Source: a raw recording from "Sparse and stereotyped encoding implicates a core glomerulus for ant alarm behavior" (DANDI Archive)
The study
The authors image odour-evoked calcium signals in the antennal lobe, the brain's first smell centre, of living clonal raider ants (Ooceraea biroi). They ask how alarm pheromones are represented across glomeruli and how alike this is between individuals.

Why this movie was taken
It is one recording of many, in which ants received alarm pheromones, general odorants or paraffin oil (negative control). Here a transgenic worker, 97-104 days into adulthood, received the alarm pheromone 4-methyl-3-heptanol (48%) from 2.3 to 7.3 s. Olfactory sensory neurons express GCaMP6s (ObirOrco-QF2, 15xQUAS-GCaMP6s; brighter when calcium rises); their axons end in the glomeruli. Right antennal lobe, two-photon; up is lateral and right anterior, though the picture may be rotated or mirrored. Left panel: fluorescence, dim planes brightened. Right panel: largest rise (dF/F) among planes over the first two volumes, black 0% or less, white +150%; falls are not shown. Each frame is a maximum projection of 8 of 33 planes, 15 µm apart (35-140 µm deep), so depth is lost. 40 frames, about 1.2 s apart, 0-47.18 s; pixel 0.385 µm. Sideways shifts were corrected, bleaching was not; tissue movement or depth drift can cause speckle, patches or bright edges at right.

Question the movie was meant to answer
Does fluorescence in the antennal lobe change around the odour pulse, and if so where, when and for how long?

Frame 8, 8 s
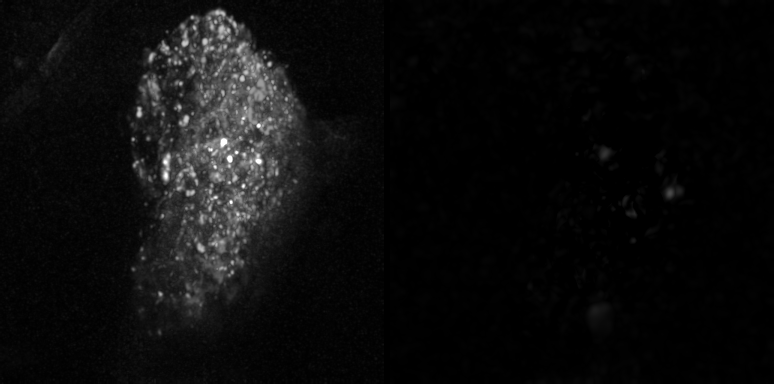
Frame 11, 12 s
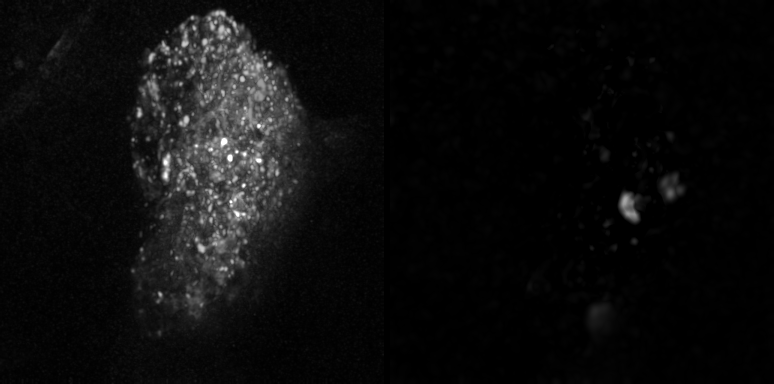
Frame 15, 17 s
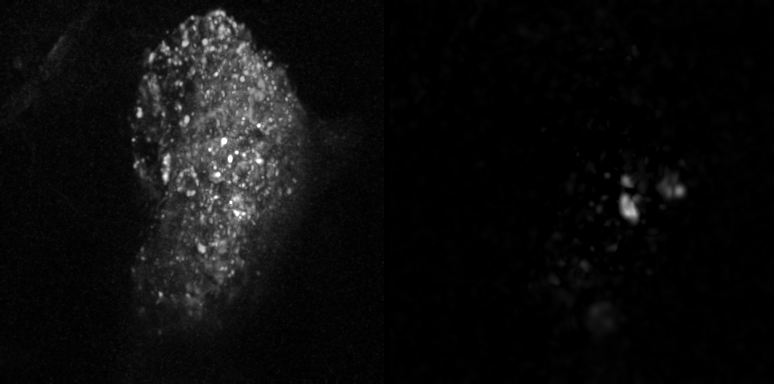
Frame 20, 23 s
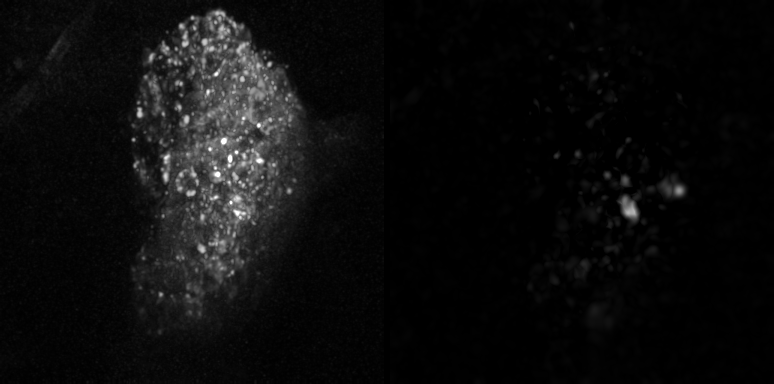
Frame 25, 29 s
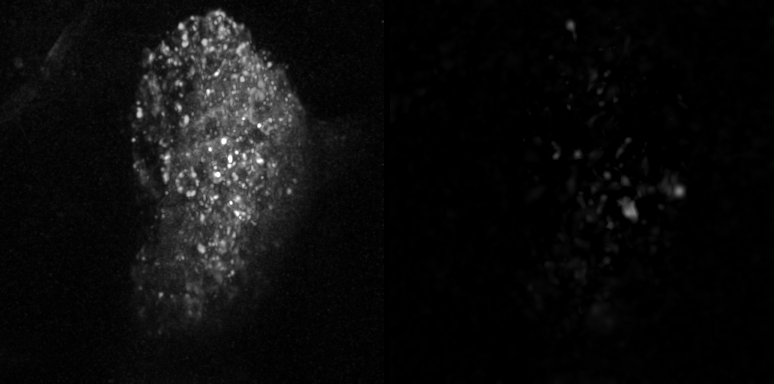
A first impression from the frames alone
Presynaptic calcium plateau outlasts the odour pulse by about 12 s and takes tens of seconds to clear. Seen: the field is only thin crescents at 8 s, is strong by 10 s, stays high to about 19 s, is roughly half by 29-30 s and is slivers by 41 s. The nominal pulse ended at 7.3 s. Known: GCaMP6s alone normally decays within seconds once calcium entry stops, and fly olfactory axons can release stored calcium for tens of seconds (PMC3226658). Inference: lingering pheromone, sustained receptor firing or store release keeps supplying calcium. An alarm signal that persists at the first synapse could prolong arousal after the odour has gone. Movement alters details, but my notes record the same slow course in a second trial.

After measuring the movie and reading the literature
Ant alarm-smell signal fades slowly after the puff
After a nominal 5-second puff of alarm pheromone, calcium in one patch of one ant's smell-nerve endings stayed near its peak for about 10 seconds and took about 30 seconds to clear in both trials examined, but nobody measured how long the odour itself stayed at the antenna.

What cannot be tested comes first: no odour trace at the antenna, paraffin trial, general odorant, spike recording or store block was available. The cause of the slow signal is therefore inferred.

The signal itself is real in 2 of 2 trials of one ant. A bean-shaped patch of sensory axon endings is silent until about 8 s, reaches half height at 9-10 s, peaks at about 16 s, stays above four-fifths of peak to about 24 s and halves at about 30 s. In the main movie it is below a tenth by about 41 s; in the second trial late movement hides the end. Its strength, 74%, compares with at most 6.2% in 332 other places. Raw fluorescence shows the same plateau, but halves later, at 34-37 s, and does not fully return. The picture's projection could distort the tail; it is unlikely to have made the response.

Compact slow fields occur in 5 of 5 other movies opened, including three other ants, but I chose them for brightness, did not match glomeruli, and several recordings move heavily. Slow clearing looks ordinary here, not special to one field.

The first reader's clock needs correcting. The bean starts about when the stated pulse ends. A 5-6 s lag is far longer than olfactory transduction (established knowledge), so odour probably arrived late and may have cleared late. A companion study describes a 3 s redirection delay and a 48% source. Lingering odour read by receptors of differing sensitivity is my best account, about 60%.

A new test supports this only in part. The anterior cluster tracks the bean almost equally while rising and falling, starting earlier and fading later, as a more sensitive reader of the same odour would, in 2 of 2 trials. A medial field does not: it is much higher during the bean's rise than its fall, so adaptation or different timing is also needed. A fast field in ant C, which I first took as evidence that the sensor can follow quickly, is not fast in raw fluorescence; I withdraw that. Sustained firing and stored calcium, the latter known in flies after 5 s of odour, remain possible. Prolonged arousal was not tested, and fly work concluded that receptor axons hold no sensory memory after odour offset.

The source paper was not openly available. The nearest paper I opened, PMC11265976, by caption plots time courses from this dataset, scores peaks at frames 9-14 and areas to frame 40, and remarks on one slow decline. What is left as new is small: timings of one unnamed field. The decisive missing measurement is odour concentration at the antenna.

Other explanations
(1) Sustained receptor firing after odour has left: about 20%. For: repeatability, fields not all following one drive. Against: no spike data; the bean-anterior pair fits one shared drive.
(2) Presynaptic store release or slow calcium extrusion: about 12%. For: flies show a store-dependent second component with 5 s odour (PMC3226658). Against: stores not manipulated, no separate second component seen.
(3) GCaMP6s kinetics or buffering alone: about 4%. Established knowledge (no paper opened) puts its decay at seconds or less; fitted constants are 10-15 s or more. I withdraw the argument that a fast field in ant C (15.7 s) proves the sensor can follow quickly: its raw half fall is 36.1 s, so that speed may be bleaching or drift.
(4) Movement, focus or display artefact: about 4% for the bean's plateau; larger for its tail and for the other movies.

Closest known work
Nearest: PMC11265976 (opened): same ant line, sensor, odour, dose and pulse; by caption plots these time courses and notes slower decline for 3-hexanone in old ants. Left as new: only measured timings for this unnamed field in 2 trials of one ant, and the bean-anterior-medial comparison.
PMC3226658 (opened, passages): fly axon terminals, 5 s odour, store-dependent prolonged component. Differs: bioluminescence, general odours, stores manipulated.
PMC5960692 (opened, passages): fly receptor-axon responses classed on, off and prolonged (median 27% prolonged), with PID-verified steep pulses and suction. Differs: most glomeruli fell rapidly; the authors conclude these axons hold no sensory memory.
PMC6581506 (opened, passages): fly axon calcium stays sustained on long timescales, not explained by sensor kinetics. Differs: concerns sustained stimuli.
PMC9941220 (search result only, not opened): alarm behaviour and chemistry of this ant.

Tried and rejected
Projection, averaging and excerpting: the right panel takes the largest rise over 8 of 33 planes, hides falls and uses a two-volume baseline. That can create edges, patches and uneven late decay, but is unlikely to create the bean's time course, which also appears in the left panel and 2 of 2 trials. It could alter half times: raw values are later for the bean (34.5-36.5 s), fail for the second trial's medial field and ant D's upper field, disagree for the main medial field (44.9 against 28.4 s), ant B's small spot (28.5 against 36.6 s) and ant C's fast field (36.1 against 15.7 s). Raw ratios themselves mix planes and depend on ring brightness. The second trial's anterior field fails to halve in 26% of shifted discs.
Movement as cause of the main bean's plateau: rejected. Saturation and repeated frames rejected for the main bean; the 6-methyl-5-hepten-2-one field saturates in up to 17% of pixels. Bleaching runs the wrong way for the bean. A check was void (integer overflow), redone as 29. One ant C disc in a check was misplaced; corrected in 29. Whether the 6-methyl-5-hepten-2-one field is the same glomerulus is unresolved. Searches 24 and 33 gave nothing usable.

